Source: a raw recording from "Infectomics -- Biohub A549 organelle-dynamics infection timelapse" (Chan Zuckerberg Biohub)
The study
Live human A549 lung adenocarcinoma cells carrying fluorescent reporters were filmed in 3D on the Mantis label-free and light-sheet microscope in three conditions: uninfected, dengue virus (MOI 5) and Zika virus (MOI 5), with 81 fields each.

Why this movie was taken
It is one of many fields collected as a resource on organelle dynamics during infection, and was not chosen for any event. This well is the uninfected control (no virus or vehicle added). Left: fluorescence, green = CAAX-mScarlet (plasma membrane), magenta = H2B-IFP (nucleus). Right: label-free phase of the same field, one plane. No channel reports infection. 11 frames, 120 min apart, from 5 to 25 h after the other wells were infected (taking the archive's 'hours post perturbation' as the first frame); 0.260 µm per pixel. Fluorescence is a projection that may not span the whole cell depth, shown at reduced size with gamma 0.7 and fixed contrast; the brightest parts can saturate. Bleaching, drift and focus are uncorrected. Fields of one well may overlap, so they are not independent replicates. Events shorter than 2 h can be missed.

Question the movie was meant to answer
How do the shape, position, number and membrane and nuclear signals of uninfected cells behave over this period, as a reference for the infected wells?

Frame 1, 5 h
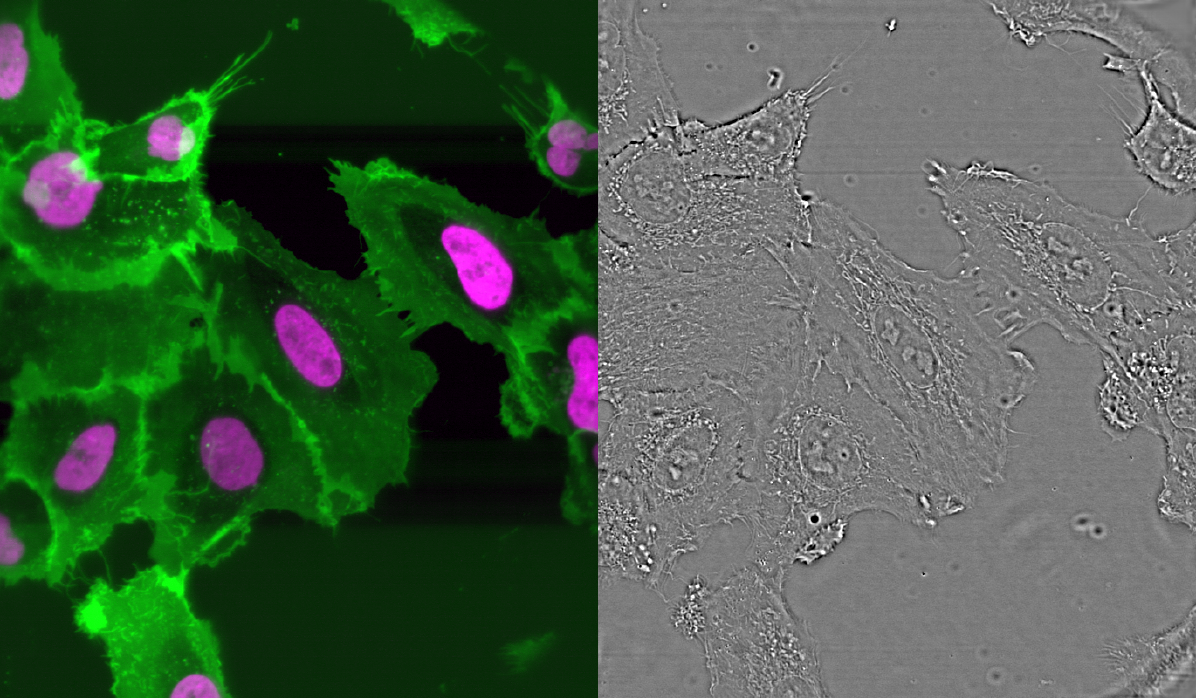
These are A549 lung adenocarcinoma cells, epithelial in origin but motile, growing as a loose sheet with open substrate still to fill. CAAX-mScarlet carries a lipid-modified tail that anchors it mainly to the inner face of the plasma membrane, so it reports cell edges, folds and some internal membranes; H2B-IFP sits in chromatin and reports nuclear shape and division. In other work, such cells spread by actin-driven protrusion, pull against adhesions, and double about once a day (23.6 h in one A549 culture, PMC7781920). With no virus here, the movie probes how much shape, position, number and signal change on their own, the baseline for judging dengue and Zika wells.

At 5 h the visible nuclei look like interphase: mostly smooth ovals with H2B-poor gaps that match nucleoli in phase, and no condensed mitotic chromosomes. Irregular nuclei are already present: one at the upper right is lobed, and the upper-left broad cell's nucleus carries a rounded H2B-positive bud about 3 µm across, probably a nuclear bleb or attached micronucleus. H2B level differs between cells, probably mostly expression differences. Central cells are flat and broadly spread, with thread-like organelles, probably mitochondria, around their nuclei. Neighbours meet along bright CAAX seams where membranes adjoin or overlap, while free edges bear ruffles and spikes. One upper-left cell extends long thin fibres, either filopodia or retraction fibres. CAAX puncta are probably endosomes, and the patches overlapping two upper-left nuclei may be perinuclear Golgi or recycling membrane.

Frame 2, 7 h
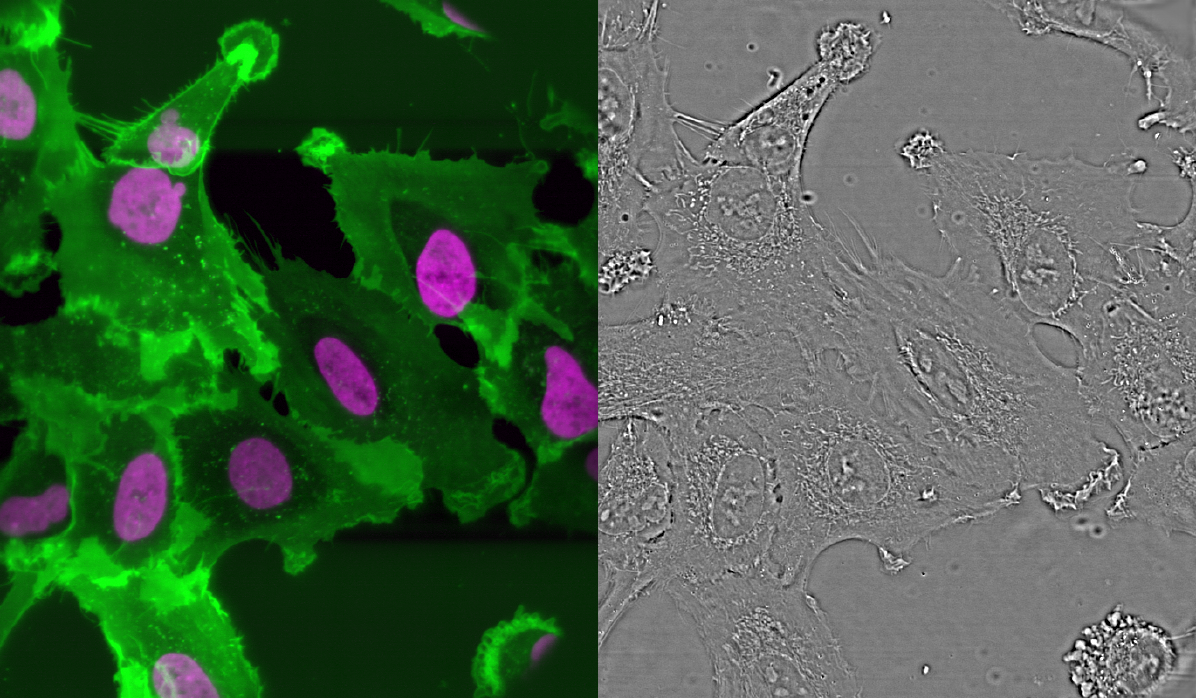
The cells are migrating and spreading into open substrate while staying connected. Several nuclei in the central and left groups moved toward the right, the upper-left broad cell furthest at more than 20 µm in two hours, while the upper-right cell moved about 9 µm the other way, toward them. The central and upper-right cells advanced flat lamellae until their margins met, leaving only small gaps. Bright CAAX patches along contacts are probably lamellipodia sliding over or under neighbours and stacking membrane, rather than more reporter being made.

The small upper-left cell has polarised: it extended a stalk tipped by a ruffled pad in the direction its fibres had pointed. That favours the filopodia reading for those fibres; the new ones on its opposite side may be retraction fibres.

No nucleus shows mitotic condensation. The upper-right nucleus turned and became more compact in outline. Its H2B fell by about a third, but so did that of the central and lower-central nuclei, and other uninfected fields of this well dim over the same two hours, so bleaching or a change in illumination explains this better than anything that cell did. A ruffled cell came in at lower right and the lobed-nucleus cell left view, so migration alone changes the count.

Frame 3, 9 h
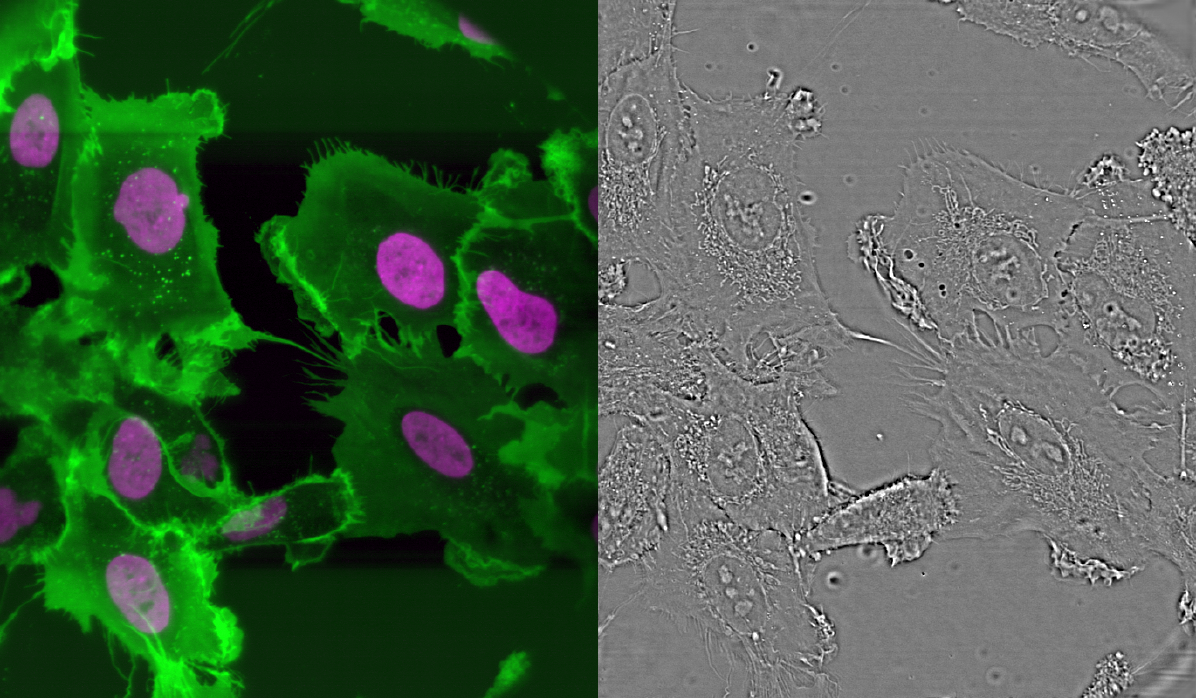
The sheet is pulling apart locally, and one cell has probably divided. The lower-central interphase nucleus is gone, and two small, dim H2B nuclei now flank its former place, each in a compact cell with bright CAAX edges. Two daughters entering G1 and respreading fit this best, though mitosis fell between frames and newcomers cannot be fully excluded.

The central cell kept moving to the right, about 29 µm in two hours, away from the left group, leaving open substrate. Its rear keeps tapered strands, and a cord still ties it to the upper-left broad cell; these are probably retraction fibres and a stretched adhesion, held while actomyosin contraction pulled the rear in. Rounding of the dividing neighbour may have helped open the gap.

Neighbours do not share one direction: the broad cell has almost stopped, the upper-right cell continues left behind a ruffled margin, and the notched-nucleus cell has followed it by about 25 µm along a CAAX seam. The small polarised cell has disappeared; fine fibres near the top edge suggest it crawled out of view. Division and migration thus both alter the count without virus.

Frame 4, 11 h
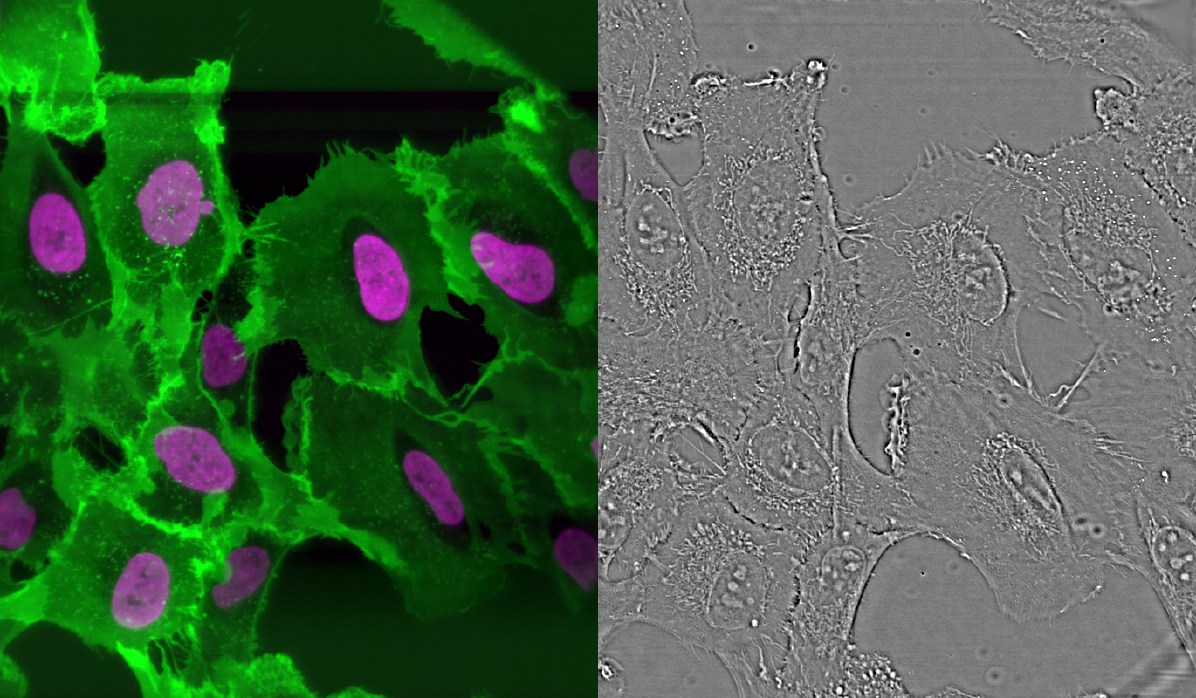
The cells are closing the gap that had opened, and the pair from the probable division is respreading. The two small nuclei have grown into smoother, separated ovals of about 165 µm² each. One daughter has moved up between the broad cell and the upper-right cell, while the other lies below; both are flatter. Each nucleus now carries roughly half of the H2B signal their presumed mother had at 7 h, as expected when replicated chromatin is shared out. This strengthens the division reading, with chromatin decondensing and adhesions re-forming in early G1.

The upper-right cell kept advancing left until it met the broad cell, where CAAX-bearing filopodia now overlap. The central cell has lost its strands and cord and raises a ruffle on that former rear edge, so its protrusive side has probably switched, perhaps through renewed Rac-driven actin assembly. A new hole with tapered strands between this cell, the upper-right cell and the notched-nucleus cell suggests that closing one gap pulled another open.

The broad cell's nucleus still carries the H2B-positive bud present since 5 h, now set off more sharply from the main outline, so this nuclear irregularity persists without virus.

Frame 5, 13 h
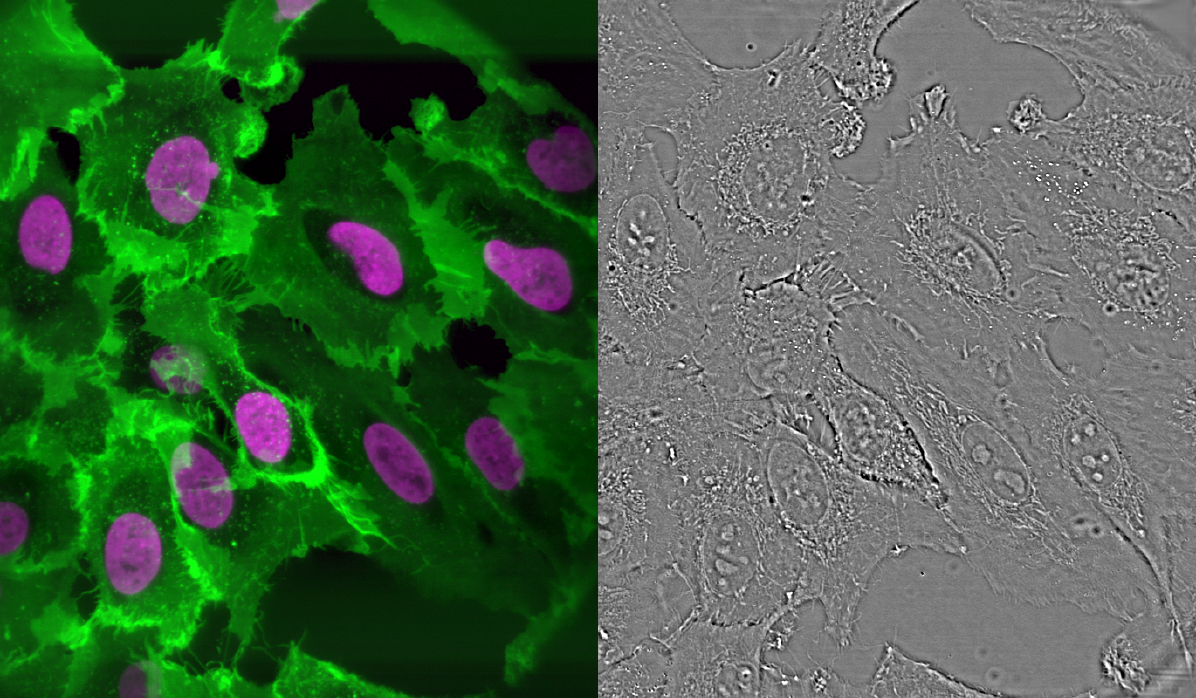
The cells are filling in the gaps between them by switching direction rather than marching as a sheet. The central cell has spread from the side where it had raised a ruffle and closed the open strip there, supporting a change of its protrusive side. The right-edge cell crawled up and left with a long tapered tail, as expected when a front advances faster than rear adhesions release. The upper-right cell pushed out a new ruffled point into open substrate, and its nucleus became longer and indented, probably squeezed as the cell reshaped.

A compact, thick cell with strong H2B and CAAX strands trailing from one end now lies beside the central cell. Its nucleus carries four to five times the H2B of either presumed daughter at 11 h, and the group holds one more bright nucleus than before, so it is probably an arriving migrant and not a daughter. The upper daughter is probably the dim nucleus below the broad cell, still small and weak in H2B; a similarly dim nucleus at the bottom edge may be its sister, though two-hour sampling leaves that open.

The broad cell spread bright CAAX lamellae toward its neighbours, and its H2B bud persists. Membrane now covers part of the dim nucleus below it, probably a neighbour's lamella or a fold. No mitotic chromosomes are visible, and the count is nearly unchanged, 13 to 14, with exits and entries at the edges.

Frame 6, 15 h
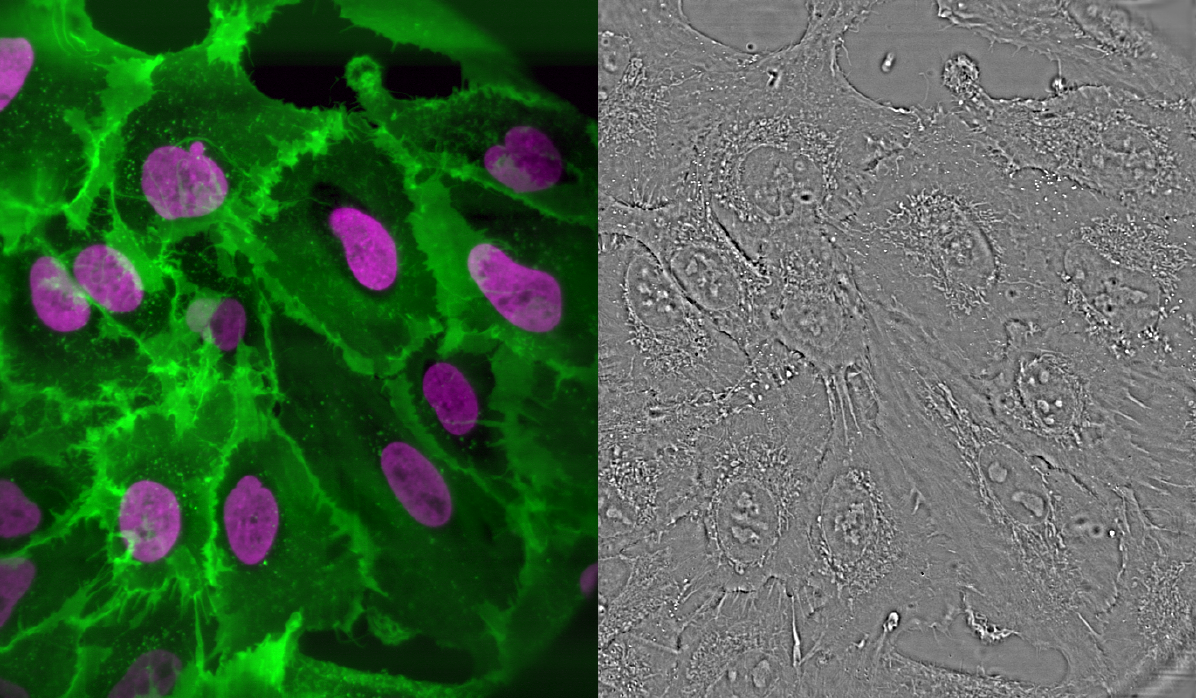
The cells are closing the sheet by moving individually into its gaps. The right-edge cell has crawled up and left into the hole beside the notched-nucleus cell, and its long tail is gone, probably because rear adhesions released. The upper-right cell no longer holds up its ruffled point; it now meets the broad cell along a continuous CAAX seam, consistent with lamellae overlapping where protrusion meets a neighbour.

The broad cell's nucleus has probably rotated, since its long axis and its bud turned the same way, by roughly 85° and 55°. It has also broadened by about a tenth in area, probably as the cell flattened. Its H2B outline remains as convex as before, so the apparent cleft beside the bud comes from CAAX-bearing membrane crossing the nucleus, either surface folds or a neighbour's margin, and not from a deep indentation of the nucleus.

A second nucleus now lies against the left cell's nucleus. Each of the two holds about as much H2B as the single left nucleus did at 13 h, which argues against a division, and the compact bright cell has vanished from the central group. It is therefore probably a central cell that migrated there, though two-hour sampling leaves its identity uncertain. Extra nuclei at the edges raise the total to about 17, and none is mitotic.

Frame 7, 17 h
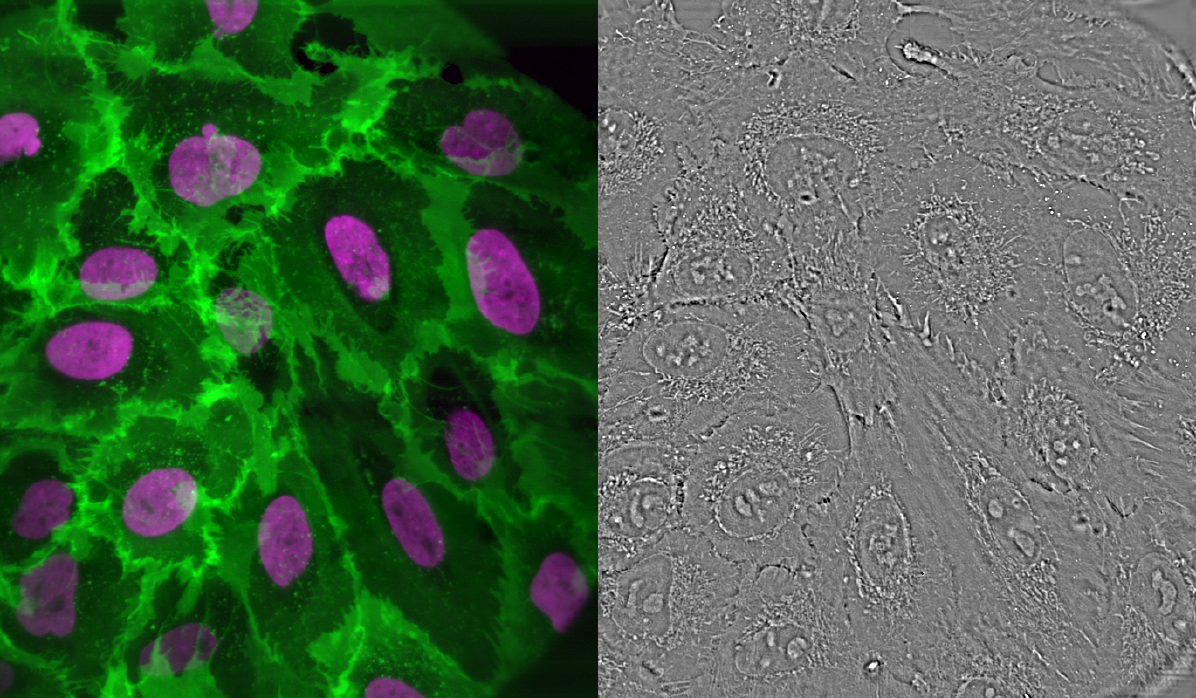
The cells have nearly completed the sheet: the large gaps along the top and bottom are now covered by spread cells, leaving mainly a small opening near the top. The dark upper-right corner is not bare substrate, because phase shows cells there beyond the fluorescence field. Spreading and immigration explain the closure better than division here, since the extra nuclei are at the edges (about 19 in total) and none is mitotic.

The paired left nuclei have separated, turned sideways and now lie on either side of a CAAX seam, so they belong to two cells rather than one binucleate cell. Confluent cells still overlap: a sharp-edged membrane sheet covers part of the upper one, and a fringed sheet covers most of the dim nucleus below the broad cell, favouring a neighbour's lamella over a fold.

The right-edge cell has reversed, moving back down about 13 µm, so contact has not stopped motility. The broad cell's nucleus keeps its bud and looks heart-shaped only because a band of CAAX-bearing membrane crosses it; its chromatin outline stays a broad, convex oval. A nucleus at the left edge is also knobbed, so irregular nuclei here need no infection.

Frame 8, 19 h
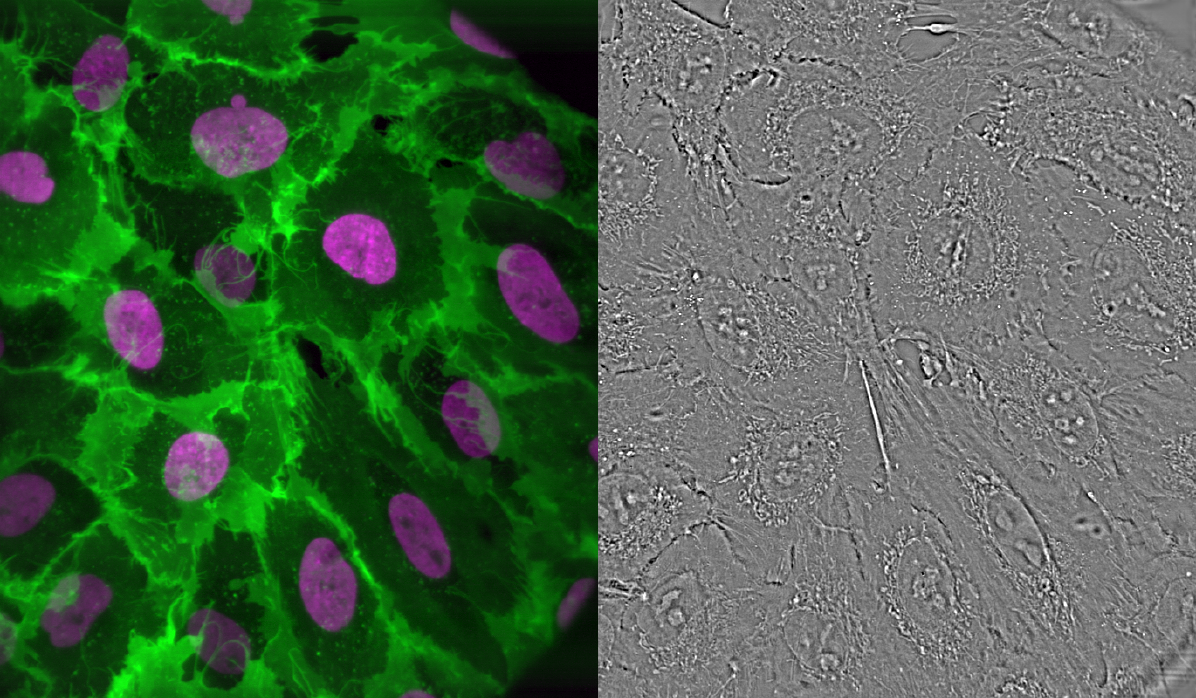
The near-closed sheet keeps remodelling: its cells pull off one another and reopen small holes. A new hole lies near the centre, with strands beside it and a straight, high-contrast line nearby in phase, probably a membrane margin or fold held under tension as neighbours retract.

The fringed sheet has largely withdrawn from the dim nucleus, leaving curved CAAX fibres looping over it. This strengthens the reading of a neighbour's lamella; the fibres are probably retraction fibres or long filopodia lying on the cell below, now slack rather than pulled straight.

The left pair has broken up. The brighter nucleus probably turned and moved inward with its H2B signal almost unchanged. The whereabouts of its partner are unclear: the nucleus newly seen at the upper left carries only a little over half of the partner's H2B, so it is more probably an arrival.

The membrane band over the broad cell's nucleus has moved off its middle, and the nucleus shows as a smooth oval with its bud, so the overlap was transient while the bud is stable. Edge arrivals lift the count to about 22, with no mitosis visible.

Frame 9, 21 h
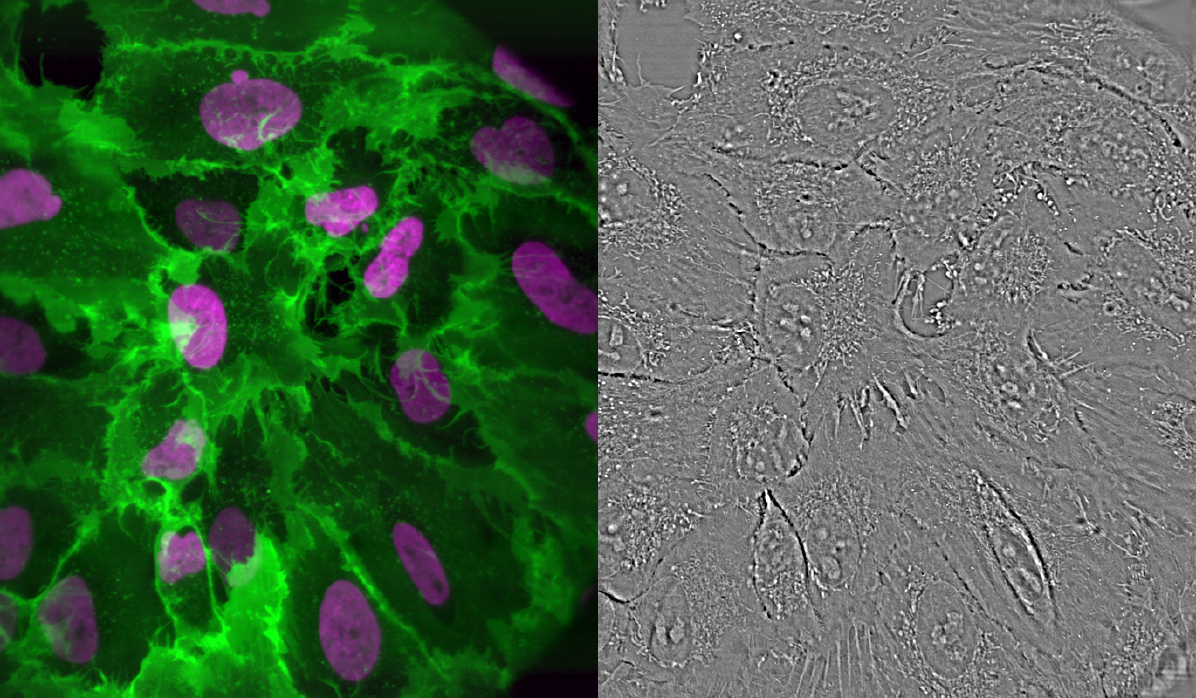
Two cells in the sheet have probably divided. Beside the broad cell, the upper-right cell's single bright nucleus has been replaced by two smaller, similarly bright nuclei, one pinched in the middle. Below the bright-nucleus cell that came inward from the left pair and now sits at the centre, another nucleus gives way to two small, irregular ones joined by a CAAX-rich bridge with gaps in it. This fits daughters re-forming nuclei and respreading in early G1. Mitosis again fell between frames, so migration remains an alternative, especially for the lower pair. A tiny H2B spot lies near the upper pair, perhaps a micronucleus from a lagging chromosome.

Rounding and respreading probably helped rearrange the neighbours: a filopodia-lined hole now lies beside the upper pair, while the earlier central hole has closed. The cell now at the centre has moved about 17 µm inward, so that its margin borders the new hole, and it extends ruffles along its lower margin that show as high-contrast spikes in phase. The straight line is gone, so it was transient.

The upper-left nucleus has gone, leaving bare substrate edged by strands, and the total stays near 21 because departures offset births. The broad cell's bud persists.

